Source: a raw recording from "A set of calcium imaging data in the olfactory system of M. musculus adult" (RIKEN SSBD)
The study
In vivo two-photon GCaMP imaging of the adult mouse olfactory system, from sensory neurons to mitral/tufted (M/T) cells. The collection was made to compare activity during nasal airflow (natural breathing, artificial sniffing or continuous flow) and during odors at several dilutions.

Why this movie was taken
It is trial 1 of repeated trials in field anterior1 at airflow rate 50 (probably mL/min); the same series has rates 100 and 200. It shows M/T cell dendrites in olfactory bulb glomeruli; GCaMP (variant not recorded) brightens when calcium rises. Both panels show the same 509 x 509 µm field, 1.99 µm per pixel. Left: fluorescence in gray, fixed contrast, lightly smoothed. Right: dF/F against the mean of 0-9 s, 4 µm blur: black no change, red +30%, yellow +80%, white +150% or more, blue -25%, cyan -50%. There are 104 frames, 0.429 s apart, 0.0 to 44.2 s, as a 3-frame running mean. Stimulus times are not recorded; onset near 13 s is only inferred from sampled trials, and the end is unknown. No motion or bleaching correction; detector offset not subtracted. Single sniffs cannot be resolved, and fast flicker or banding may be aliasing.

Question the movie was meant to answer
Does M/T dendrite calcium in these glomeruli change during nasal airflow at this rate and, if so, where, when and in which direction?

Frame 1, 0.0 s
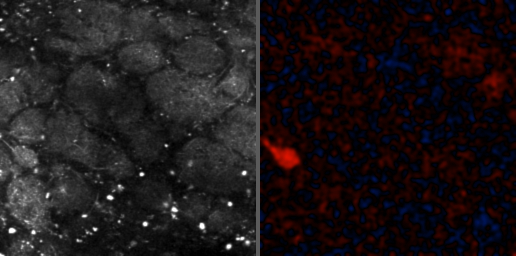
Mitral and tufted (M/T) cells are the output neurons of the olfactory bulb, and each typically sends one apical dendrite into a glomerulus, where it branches into a tuft. The rounded, hazy territories here, many about 70-120 µm across, are those tufts packed together; the darker seams between them probably hold unlabelled periglomerular cells and glia. In other work, sensory axons expressing the same odorant receptor converge on a glomerulus and excite the tufts with glutamate, while local interneurons inhibit both partners. Sensory neurons also vary in mechanosensitivity, and airflow alone has been reported to activate sensory axons in about half of glomeruli and mitral dendrites in about 80% (review passage in PMC13116878). The experiment asks which tufts it drives or suppresses.

At this moment the M/T network is near its resting state, with most glomeruli within a few percent of baseline. One small glomerulus at the left edge is the exception: its signal averages about 23% above its own 0-9 s mean, a minimum because the detector offset dilutes every percentage, and the rise continues into a thin process entering it, probably an apical dendrite. Because this precedes the inferred airflow onset, it is probably spontaneous or breathing-driven activity. Two glomeruli at the upper right are raised faintly, by about 5-10%. The bright puncta show no matching change and cannot be identified from fluorescence alone.

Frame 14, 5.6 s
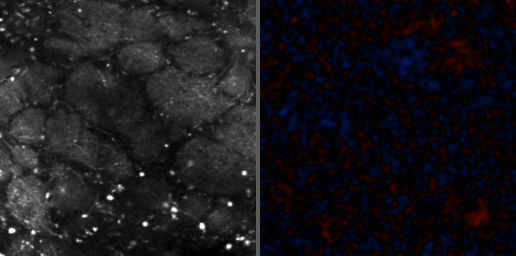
The small left glomerulus is active in separate bouts, not continuously. Its calcium signal fell to baseline by 1.7 s, dipped to about -9% at 2.6 s, rose again to about +14% by 4.7 s, and is back near baseline now. The dip is probably the trough between bouts, since the 0-9 s mean includes the peaks, so it need not mean inhibition. The thin process rose and fell with the tuft, which supports its being a dendrite of the same active cells.

In other work, external tufted cells burst intrinsically and can be entrained by sensory input (PMC13116878). In slices they burst at about 2-3 Hz (PMC5776129), too fast to resolve here, so each bout would be a run of bursts shared by the tufts of one glomerulus. Aliased breathing could also produce this slow waxing and waning. In repeats of this trial the same glomerulus fluctuates at different times, which fits activity that is not set by the trial.

Neighbours do not share its timing: a small glomerulus at the lower right rose to about +7% by 4.7 s and remains weakly raised, while most others stay within noise. Before the inferred airflow onset, spontaneous activity is thus local to individual glomeruli, and a later airflow response must exceed these bouts.

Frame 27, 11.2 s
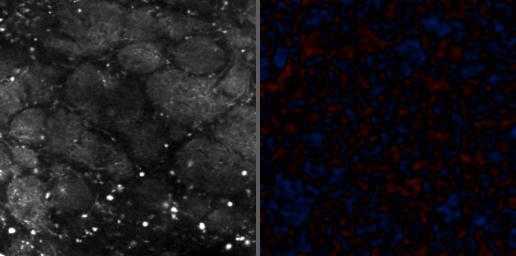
The glomeruli keep fluctuating independently, and no field-wide calcium rise has appeared before the inferred airflow onset. Tufts in the small left glomerulus fall to roughly 10-13% below their mean by 6.4 s and stay there through 8.6 s, with the connected process also dimmed. They are near baseline at 9.4 s, dip again to about -10% at 10.3-10.7 s and are back near baseline now, with no new positive bout.

The adjoining glomerulus just above rises by only about 5% at 6.9-7.7 s and is nearly back to baseline by 8.6 s, while its neighbour is still low. Lateral inhibition through periglomerular or short-axon cells could produce that opposition, but a single overlap this small could be chance. The low phase may still be largely a loss of spontaneous bursting, measured against a mean that includes the earlier peaks.

The larger upper-right oval glomerulus goes from about +3% to -5% by 9 s, and the smaller oval beside it peaks briefly near +5% at about 7 s. Breathing phases differing between glomeruli, seen through aliasing, could explain this too. Brief dips of 5-13% therefore cannot by themselves count as airflow suppression.

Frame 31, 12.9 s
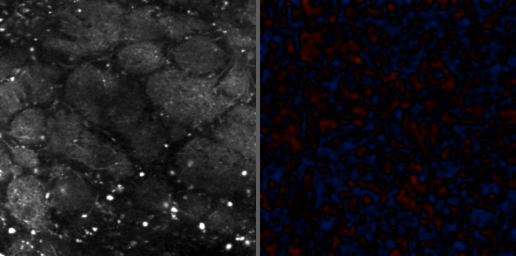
The small left glomerulus resumes its spontaneous bouts, so its earlier quiet phase was a pause rather than lasting suppression. Its tufts go from baseline at 11.2 s to roughly +12% at 11.6 and 12.0 s, then fade to +4% at 12.4 s and lie at baseline by 12.9 s. Calcium rises across most of the glomerulus together, as expected if synchronized firing of its M/T cells opened calcium channels throughout the tufts. Frame averaging probably stretches and flattens this event, so the real bout may have been shorter and stronger. A breathing-locked input remains possible.

The larger glomerulus below it recovers from a faint dip without joining in, which again shows local control. No other glomerulus departs from baseline by more than a few percent. Because no coordinated change follows at 12.9 s, I see no airflow response yet; the bout matches the earlier ones in size and place.

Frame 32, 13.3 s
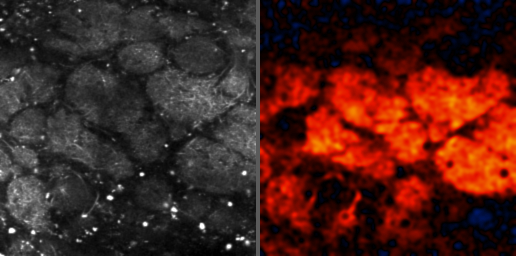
Most glomeruli through the middle of the field switch on together, the first coordinated M/T response in this trial. The tuft signal averages about 25-40% above baseline within one frame, far beyond the local bouts, and the timing fits the inferred airflow onset. Averaging dilutes the newly active frame with quiet ones, so the true jump may be up to three times larger. A likely cause is airflow-driven sensory axons releasing glutamate onto many tufts at once. The same glomeruli rise in the same frame in five other trials of this field, which makes a chance breath or spontaneous event unlikely, although odor carried by the stream remains possible.

Seams that rise less than the tufts and unchanged puncta argue against a brightness artifact. The glomerulus just above the process-bearing left-edge one and the round one at lower left stay near baseline, so recruitment is selective. The process-bearing glomerulus and its process rise only about 12-15%, like an earlier bout, so its recruitment is not yet clear. A thin process beside the round one brightens too, probably a dendrite serving another tuft. The upper glomeruli, including both ovals, barely rise, but the scan may have passed them before onset. A dip of about 6% at lower right is no larger than one there near 10.5 s and cannot be called suppression.

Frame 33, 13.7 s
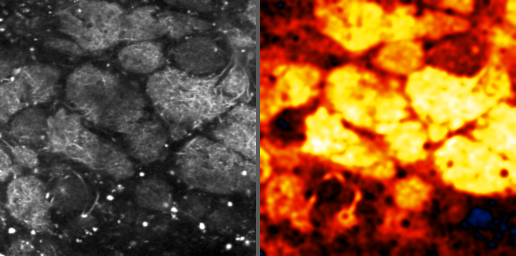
The M/T response now spans most of the field, and the upper glomeruli have joined it. The two largest uppermost tufts go from near baseline to roughly 75-80%, which supports the idea that the scan passed them just before onset. Through the middle, the GCaMP signal about doubles, to roughly 70-110% above baseline, densest in the large glomerulus below the ovals and its right-hand neighbours. Such a doubling is what frame averaging would make of one abrupt, sustained rise, so the tufts need not be recruiting slowly.

Neighbours still differ sharply, probably because their sensory inputs differ in airflow sensitivity. The smaller oval reaches about 60%, while the larger oval and the small upper-left glomerulus gain only about 20%, some of it perhaps out-of-focus light, which probably also explains the brighter seams. The process-bearing left-edge glomerulus has now clearly joined at about +43%, together with its process, more than three times its last bout. The glomerulus just above it stays at about +4%, and the round lower-left one stays quiet while processes curving around it brighten, so those probably serve other tufts.

The lower-right dip persists at only about -5%, within that glomerulus's earlier fluctuation, so inhibition there is not established.

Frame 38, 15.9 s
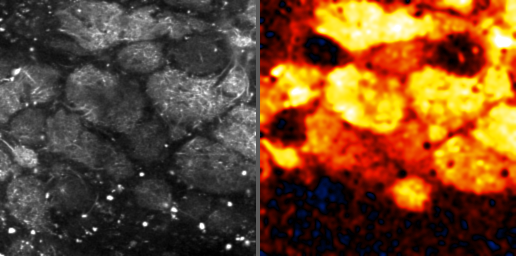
The M/T response peaks and is already falling, at different rates in different glomeruli, probably because adaptation and inhibition balance excitation differently in each. Most tufts peak near 14.6 s and many exceed +150%. By 15.9 s the upper and central glomeruli still hold about +75-125%, and a small lower-middle one about +73%, while the elongated left-central glomerulus drops to about +25-50%. Sensory adaptation, periglomerular inhibition or fading airflow could cause this. In a repeat at rate 200 several tufts stay active to about 23.5 s, so if delivery was timed alike, air is probably still flowing here and adaptation or inhibition is likelier. GCaMP's slow decay hides the exact timing.

The weakly responding glomeruli also brightened: the larger oval reached about +49% and the small upper-left one about +43% at 14.6 s, some of it possibly out-of-focus light from their strongly active neighbours. Both then fall early, to about +8% and to baseline by 15.9 s. The round lower-left glomerulus never exceeds about +8% and ends within 3% of baseline, so no suppression is shown there, and the earlier lower-right dip has ended.

The process-bearing glomerulus at the left edge peaks late, near 15.0 s at about +138%, together with its process.

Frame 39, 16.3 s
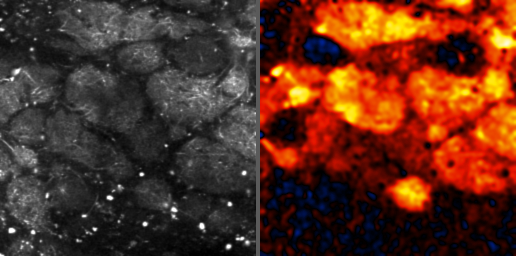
The M/T response is now declining together across most glomeruli, which suggests that their shared excitatory drive has weakened. In one frame, the upper and central tufts fall from roughly +75-125% to +45-75%, and the elongated left-central glomerulus falls to about +10-25%. Sensory adaptation, feedback inhibition or fading airflow could each do this; the end of a breath is less likely, because repeats decline with nearly the same timing. GCaMP decay and frame averaging probably make the fall look slower than the loss of firing.

The small lower-middle glomerulus keeps most of its signal, near +65%, as does the round one at the right end of the large glomerulus below the ovals, near +75%, so their input or intrinsic firing probably outlasts that of their neighbours. The small upper-left glomerulus now drops below rest, to roughly -7%, right up to its own border, while nearby tufts are still bright. Broad dimming alone explains that poorly, so local inhibition or loss of its spontaneous activity is more likely. The larger oval is back near its baseline.

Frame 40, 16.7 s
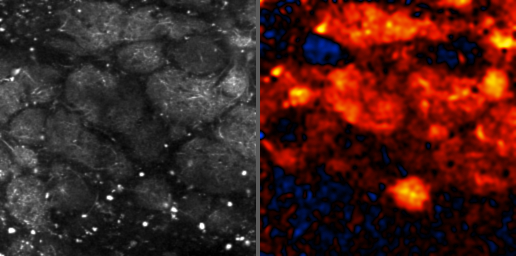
The shared M/T response keeps collapsing, and its end is now staggered between glomeruli. The large lower-right glomerulus loses about half its remaining signal, from roughly +31% to +15%, while the upper and central tufts fall to about +27-43%. Losing that much in 0.43 s is fast enough to be mainly GCaMP decay after firing has largely stopped, though the unknown variant leaves this a guess.

Two small glomeruli hold out at about +55-65%: the lower-middle one and the round one at the right end of the large glomerulus below the ovals. Their excitation probably lasts longer, or less local inhibition cuts it off. Within the fading right-hand glomeruli, short thin segments stay brighter than the surrounding tuft, probably single dendrites whose cells fire longer or clear calcium more slowly.

The small upper-left glomerulus deepens to about -11% across its area, strengthening the case for local suppression there, by inhibition or lost spontaneous firing. The larger oval is simply at its baseline.

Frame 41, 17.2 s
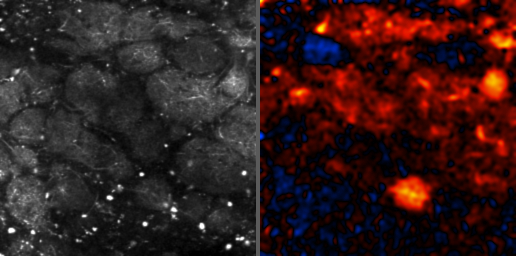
Most tufts are nearly back to rest, while a few glomeruli and thin segments still hold raised calcium. The two round left-central tufts lose about half their remaining signal again, from roughly +27-35% to +15-17%, and the uppermost tufts drop to about +18-25%. Halving in successive frames fits passive calcium clearance and GCaMP decay after firing has largely stopped. The process-bearing glomerulus at the left edge returns to about baseline with its process.

The small lower-middle glomerulus and the round right-hand one lose much less, staying near +50-55%. Indicator decay alone should not spare them, so their M/T cells probably keep firing, although slower calcium clearance is possible. Thin segments in the large glomerulus below the ovals also stand out more as the surrounding tuft fades, so persistence varies even within one glomerulus.

The small upper-left glomerulus holds near -13%, well beyond its earlier fluctuation of about 5%, so local suppression there is plausible. The larger oval is at rest on average, only mottled with low patches. The diffuse lower-left dip is just a few percent and may be general dimming.

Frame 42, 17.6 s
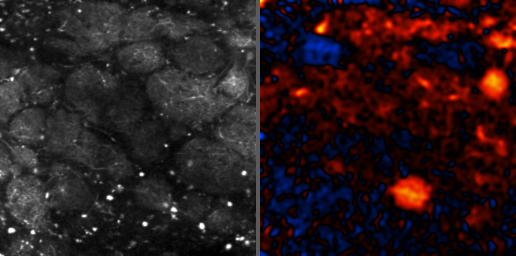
The shared M/T response is nearly over through the middle of the field, and the long-lasting glomeruli have also begun to wind down. The round left-central pair falls from about +15-17% to +8%, while the uppermost tufts hold about +10-20%, so some of them probably have a slower tail of input or calcium clearance. The small lower-middle glomerulus slips to about +43%, and the round right-hand one stays slightly higher at about +53%. Their gradual decline fits firing that tapers off, but slow calcium clearance could look the same.

Thin segments in the large glomerulus below the ovals still outlast the tuft around them, at about +30% against +12%, as expected if a few dendrites remain active or clear calcium slowly.

The larger oval is about 3% below its mean, which is no more than its fluctuation before onset. The small upper-left glomerulus stays near -14%, so its suppression has outlasted most of the excitation.

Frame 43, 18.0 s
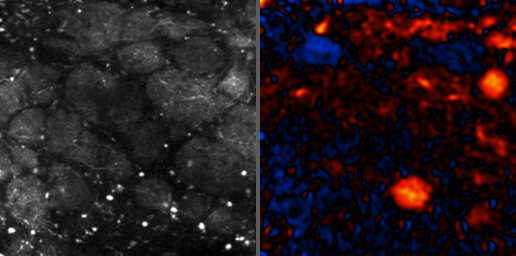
The M/T field has split into a recovered majority and a small persistent set, which suggests that the common airflow-timed drive has been lost by most tufts and local differences now dominate. The left-central pair slips to about +5%, close to noise, and the uppermost tufts fade to about +5-15%.

The small lower-middle glomerulus barely changes, near +42%, and the round right-hand one slips only to about +49%. Their decline has slowed, which passive calcium clearance alone explains poorly, so their M/T cells probably still fire, driven by lingering sensory input or by bursting within the glomerulus. One interval cannot establish a plateau.

The larger oval is now weakly low across nearly its whole area, around -5%, while the small upper-left glomerulus holds near -15%. A short bright segment just above the latter still carries about +55%, so suppression there is local, through inhibition or lost resting activity. A small lower-right glomerulus has crept up to about +11%, hardly more than its fluctuation before onset.

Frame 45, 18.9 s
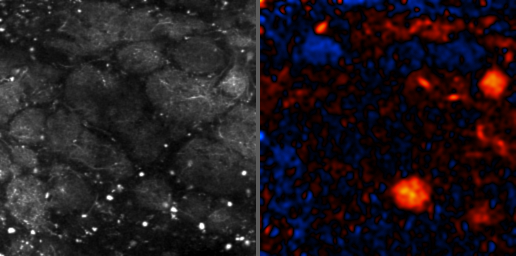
The smaller oval's M/T tufts complete their recovery, slightly below their resting mean on one side, while the persistent glomeruli still hold their calcium. The smaller oval goes from about +6% at 18.0 s to -2% by 18.9 s, a difference too small to distinguish from rest. The larger oval stays near -6% and the small upper-left glomerulus near -14%. Simple recovery should stop at baseline, so in the upper-left glomerulus inhibition outlasting the excitation, reduced firing after a burst, or lost spontaneous activity may contribute. The same undershoot appears in three repeats at this rate, so it is not a chance dip.

The small lower-middle glomerulus remains near +45% and the round right-hand one slips only slightly, to about +44%, strengthening the case for continued firing over passive clearance. Two short segments in the large glomerulus below the ovals also persist at about +35% as its tuft nears rest. By contrast, a tuft at the upper right edge falls from about +27% to +8%, so its tail was only a slower decay. The small lower-right glomerulus has crept up to about +14%, a weak local rise.

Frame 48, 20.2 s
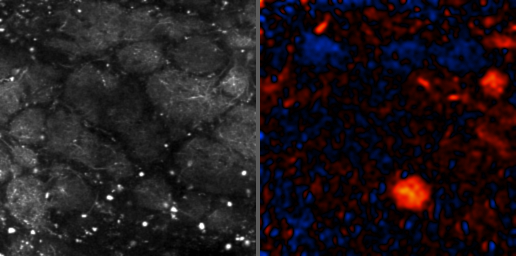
The M/T field is mostly at rest, but activity and suppression persist in separate glomeruli, so local differences rather than shared drive now set tuft calcium. The small lower-middle glomerulus has lost little since about 18 s and still holds about +40%. Such slow loss is hard to explain by clearance alone and favours ongoing firing. The round right-hand glomerulus instead falls from about +44% at 18.9 s to +30%, so the two long-lasting responses are ending independently.

A bright segment near the right edge fades from about +24% to +14% while the tuft around it stays nearly constant at about +5%, suggesting that this dendrite is finally clearing calcium. A small patch at the upper right edge climbs back from about +8% to +16%, so a local bout or breathing-driven input may be starting.

The small upper-left glomerulus stays low at about -11%, so its suppression is sustained. Both ovals are only 4-5% low, close to their earlier fluctuation. The weak dip in the process-bearing left-edge glomerulus recovers to baseline.

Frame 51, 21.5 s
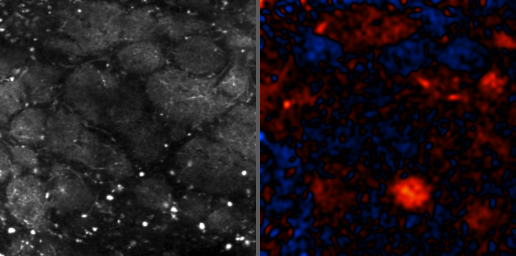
Weak local activity is returning in individual glomeruli while the long-lasting airflow-timed responses wind down. From 20.6 s the large uppermost glomerulus rises to about +6%, evenly and up to its own border, while the tuft beside it turns slightly low, near -5%. The round lower-left glomerulus climbs from noise to about +7%, and a small lower-right one follows to about +10%. These rises are much smaller and less synchronous than the response near 13 s, so spontaneous bursting or aliased breathing is likelier than a strong renewed shared drive.

The small process-bearing glomerulus at the left edge dips to about -7% together with its process, as it did between bouts before the response, so its fluctuation has probably resumed.

The small lower-middle glomerulus slips to about +32% and the round right-hand one to about +19%. Both are now slow declines, leaving prolonged firing or slow calcium clearance possible. The small upper-left glomerulus stays near -8%, so its suppression still outlasts the shared excitation; both ovals remain about 5% low.

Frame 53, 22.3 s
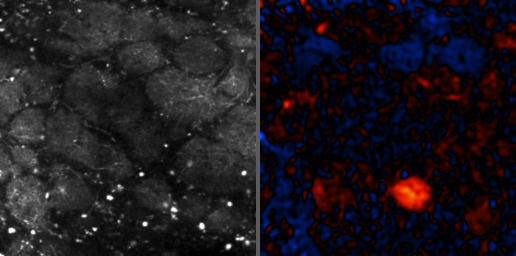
The M/T cells of the round right-hand glomerulus are probably ending their prolonged firing, leaving the small lower-middle glomerulus as the only strong holdout. The right-hand tuft falls from about +19% at 21.5 s to +15% at 21.9 s and +7% by 22.3 s, the end of a fall that took it from +30% in about two seconds. Calcium and GCaMP can therefore drop steadily there, so slow clearance poorly explains its earlier persistence. In repeats the same tuft declines differently, once brightening again to about +47% at this time, which also favours firing of variable length over a fixed slow clearance. A local inhibitory dip could contribute. The lower-middle tuft stays near +36%, again showing independent control.

The large uppermost glomerulus returns almost to baseline, so its rise was a brief bout, either spontaneous or breathing-driven. The round lower-left glomerulus instead stays raised at about +7%; resumed spontaneous activity could explain so small a change.

Both ovals remain about 6% low across most of their area, and the small upper-left glomerulus stays near -7%, so weak suppression there persists even as neighbouring excitation ends.

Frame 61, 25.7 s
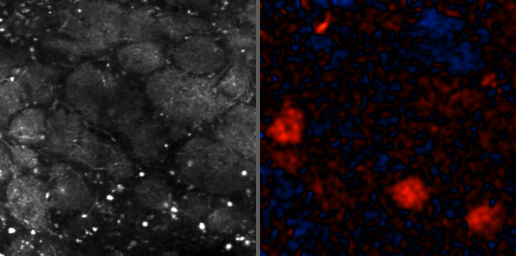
The M/T network is shifting into a new local pattern: two separate glomeruli switch on while some suppressed ones recover. The glomerulus just above the process-bearing one, which stayed nearly quiet at the 13 s onset, climbs from about +5% at 24.0 s to +20% by 25.7 s. The small lower-right glomerulus follows nearly the same course, to about +19%. Both build over more than a second, rather than jumping like the onset response, and tufts between them stay near rest. The first glomerulus makes the same slow rise at the same time in five other trials of this field, so it is a delayed stimulus-timed response rather than a spontaneous bout. In a repeat at rate 200 the uppermost tufts collapse between 23.6 and 24.5 s, so airflow probably ends about then and this is plausibly an airflow-off response, through release from inhibition or delayed excitation. The lower-right rise repeats less reliably.

The process-bearing glomerulus goes from a dip to about +9%. The smaller oval and the small upper-left glomerulus return almost to baseline by 25.7 s, so inhibition there is probably lifting or resting activity resuming; the larger oval is still about 4% low.

The lower-middle glomerulus declines to about +23%, and the round lower-left one holds near +5%.

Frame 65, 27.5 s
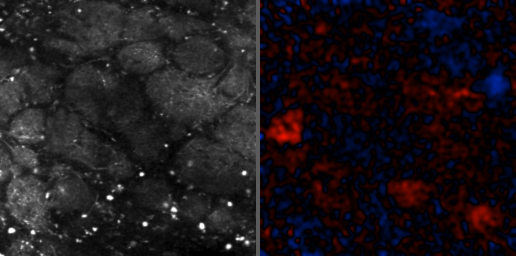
The last strong holdout, the small lower-middle glomerulus, is now losing its prolonged excitation. Its tuft stays near +24% from 25.7 to 26.6 s, then falls to about +15% at 27.0 s and +10% at 27.5 s. Having held up for so long, it can evidently lose calcium quickly, so slow clearance poorly explains its persistence. More likely its M/T cells kept firing until sensory or intrinsic drive waned, or inhibition cut them off. Repeats show the same long tail but a more gradual end, so the abrupt step belongs to this trial.

The round right-hand glomerulus now falls below rest, reaching about -10% by 27.0 s and holding there. The dip fills the tuft while a thin segment in the adjoining large glomerulus rises to about +20%, so field-wide dimming cannot explain it. Two of three repeats at this rate dip similarly here, so local inhibition or paused resting firing after the prolonged response is more likely than a chance trough.

The glomerulus above the process-bearing one peaks near +24% at 26.2 s and eases to about +15%, while the small lower-right one fades from about +20% to +13%. The larger oval stays within a few percent of rest.

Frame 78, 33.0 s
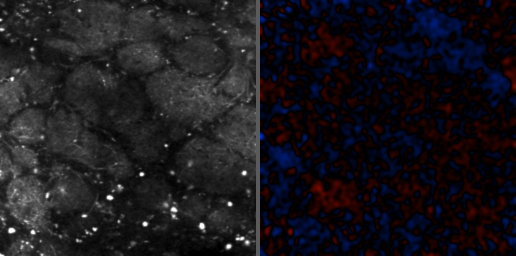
The M/T network is winding down its late responses. The glomerulus just above the process-bearing one keeps its signal near +16-19% until 30.0 s, weakens to about +8% by 32.2 s and is close to rest at 33.0 s. Repeats show the same rise and slow fade, so excitation or disinhibition left by the stimulus was probably decaying. The process-bearing neighbour dips to about -8% at 30.0 s while this one is still high, and again at 33.0 s after it quiets, so simple inhibition between the two does not explain both dips.

The small upper-left glomerulus, suppressed after the airflow-timed response, instead rises to about +12-15% at 31.3-32.2 s, then fades to +5%. Repeats at this rate also show it turning from about -10% to about +7-14% between 28 and 32 s, so rebound after suppression is more likely than an unrelated spontaneous bout.

The small lower-middle glomerulus trails off at about +8-11% until 30.5 s and is at +3% by 33.0 s. The round right-hand glomerulus lifts from about -13% at 27.9 s to -3% by 31.3 s but is weakly low again at 33.0 s, while the larger oval touches rest near 30-31 s and slips to about -4%, within its usual fluctuation.

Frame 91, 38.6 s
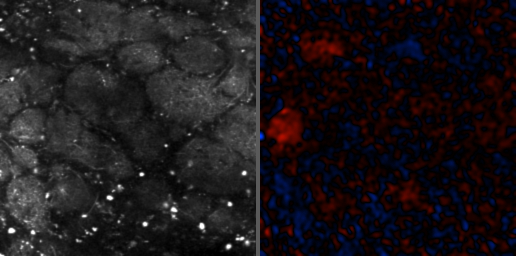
The glomerulus just above the process-bearing one begins a second, weaker slow rise. Its M/T tufts lie at about +5-7% from 34.3 to 36.9 s, then climb to about +13% by 38.6 s, filling the glomerulus up to its border. Its earlier rise recurred in every repeat, but the other rate-50 trials stay near +3-5% at this time, so this one is more likely a local bout than part of the stimulus response. Repeated bursts, or sensory drive varying with breathing, could build calcium this slowly.

The process-bearing neighbour recovers from its dip and joins at about +7-9% at 36.9-37.8 s, then returns near baseline while this one keeps rising. That brief overlap also argues against simple mutual inhibition.

The small upper-left glomerulus peaks near +15% at 34.8 s, weakens to about +4% and rises again to about +10%, so its excitability has clearly outlived its earlier suppression. The small lower-right glomerulus rises only briefly, to about +10% around 34 s. The larger oval and the round right-hand glomerulus drift within a few percent of rest, with no renewed field-wide response.

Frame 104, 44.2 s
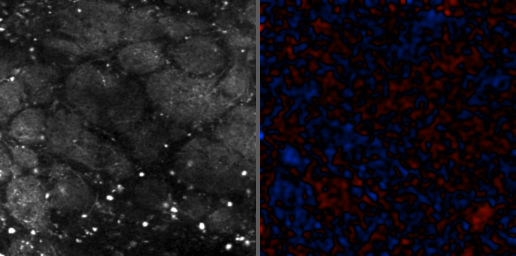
The M/T network ends the trial with weak local bouts and no second field-wide response. In the glomerulus above the process-bearing one, the signal peaks near +16% at 39.5 s, drops to about +4% by 41.2 s and is close to rest by 44.2 s, probably because burst firing stopped. The process-bearing glomerulus dips to about -9% at 40.3-41.2 s, recovers by 42.9 s and dips again after its neighbour quiets, so inhibition from that neighbour cannot explain both dips.

The small upper-left glomerulus fades to rest, while the small lower-right one climbs to about +8%. Glomeruli with airflow-timed responses also fluctuate again: the lower-middle tuft is at about +7% until 39.5 s, the round right-hand one rises briefly to about +10%, and the larger oval goes from about -3% to +6% by 43.3 s. Its weak dimming was therefore reversible.

Overall, the dominant event is the coordinated rise near 13 s, largely over by 18 s in most tufts, with selective excitation, weaker local suppression and a delayed rise in one glomerulus from about 24 s. These recur at the same times in repeats at this rate, so they follow the trial's stimulus; airflow is the probable cause, but without recorded stimulus times this cannot be proved.

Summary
Mitral and tufted (M/T) cells extend dendritic tufts into glomeruli. In other work, sensory axons excite these tufts while local interneurons inhibit both partners. Until about 13 s, calcium here rose and fell in local bouts, most clearly in a small left-edge glomerulus (about ±10-20%) and the process entering it, probably a dendrite. At 13.3 s most central glomeruli switched on together. The upper ones had joined by 13.7 s, and many tufts exceeded +150% near 14.6 s. Shared sensory drive probably caused this, because neighbours responded selectively and the response started in the same frame in five other trials of this field. Most tufts fell close to rest by about 18 s, roughly halving per frame late in the decline, as expected if firing had largely stopped. Two small glomeruli stayed active, the round right-hand one until about 22 s and the lower-middle one until about 27 s. The small upper-left glomerulus dropped to about -15% and both ovals, more weakly, to about -6%, then recovered. From about 24 s the glomerulus above the process-bearing one rose slowly to about +24%, and it does so in every repeat examined. Weak local bouts followed, with no second field-wide response. Percentages are glomerulus averages and underestimate the true change, because detector offset was not subtracted.

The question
Yes, if the inferred timing is right. M/T calcium changes sharply at 13.3-15.0 s, with a broad increase strongest in the central, upper and right-hand glomeruli. The larger oval and the small upper-left glomerulus rise less (about +40-50%, partly perhaps out-of-focus light), and the glomerulus above the process-bearing one rises only about 12%. Decreases are weaker. The clearest is the small upper-left glomerulus, below rest from about 16.3 to 25 s in this trial and below rest at the same stage in the other rate-50 repeats. The ovals' 5-6% dips are near their earlier fluctuation, though they also tend to recur, and the lower-right dip at onset is no larger than spontaneous ones. Repeatable timing makes a chance breath unlikely. Odor in the stream remains possible. In a rate-200 repeat, strong activity lasts until about 23.5 s, so if delivery was timed alike, most tufts here probably adapted or were inhibited while air still flowed.

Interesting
1. The lower-middle glomerulus held about +35-45% from 18 to 24 s, then fell to +10% by 27.5 s; repeats show the same long tail with a smoother end. Prolonged sensory input or intrinsic bursting could sustain it (moderately confident that firing persisted). Imaging sensory axons and M/T tufts together across repeats, with airflow timing, would separate these.

2. The glomerulus above the process-bearing one, nearly quiet at onset, rises from about 24 s in all six trials examined, and the small upper-left one turns from suppressed to weakly raised in the rate-50 trials. These are probably airflow-off or rebound responses rather than spontaneous bursts (moderate confidence in the stimulus link, low in the mechanism). Changing airflow duration and blocking GABA receptors locally would test it.

3. Responses differed below the glomerular scale. Curved processes brightened around the quiet round lower-left glomerulus at 13.7 s, and segments in the large glomerulus below the ovals outlasted its tuft at 17.6 s. Dendrites may serve other tufts, and sister cells may fire for different durations (moderate confidence in the difference, low in its cause). Sparse labelling with faster volumetric imaging could trace them.

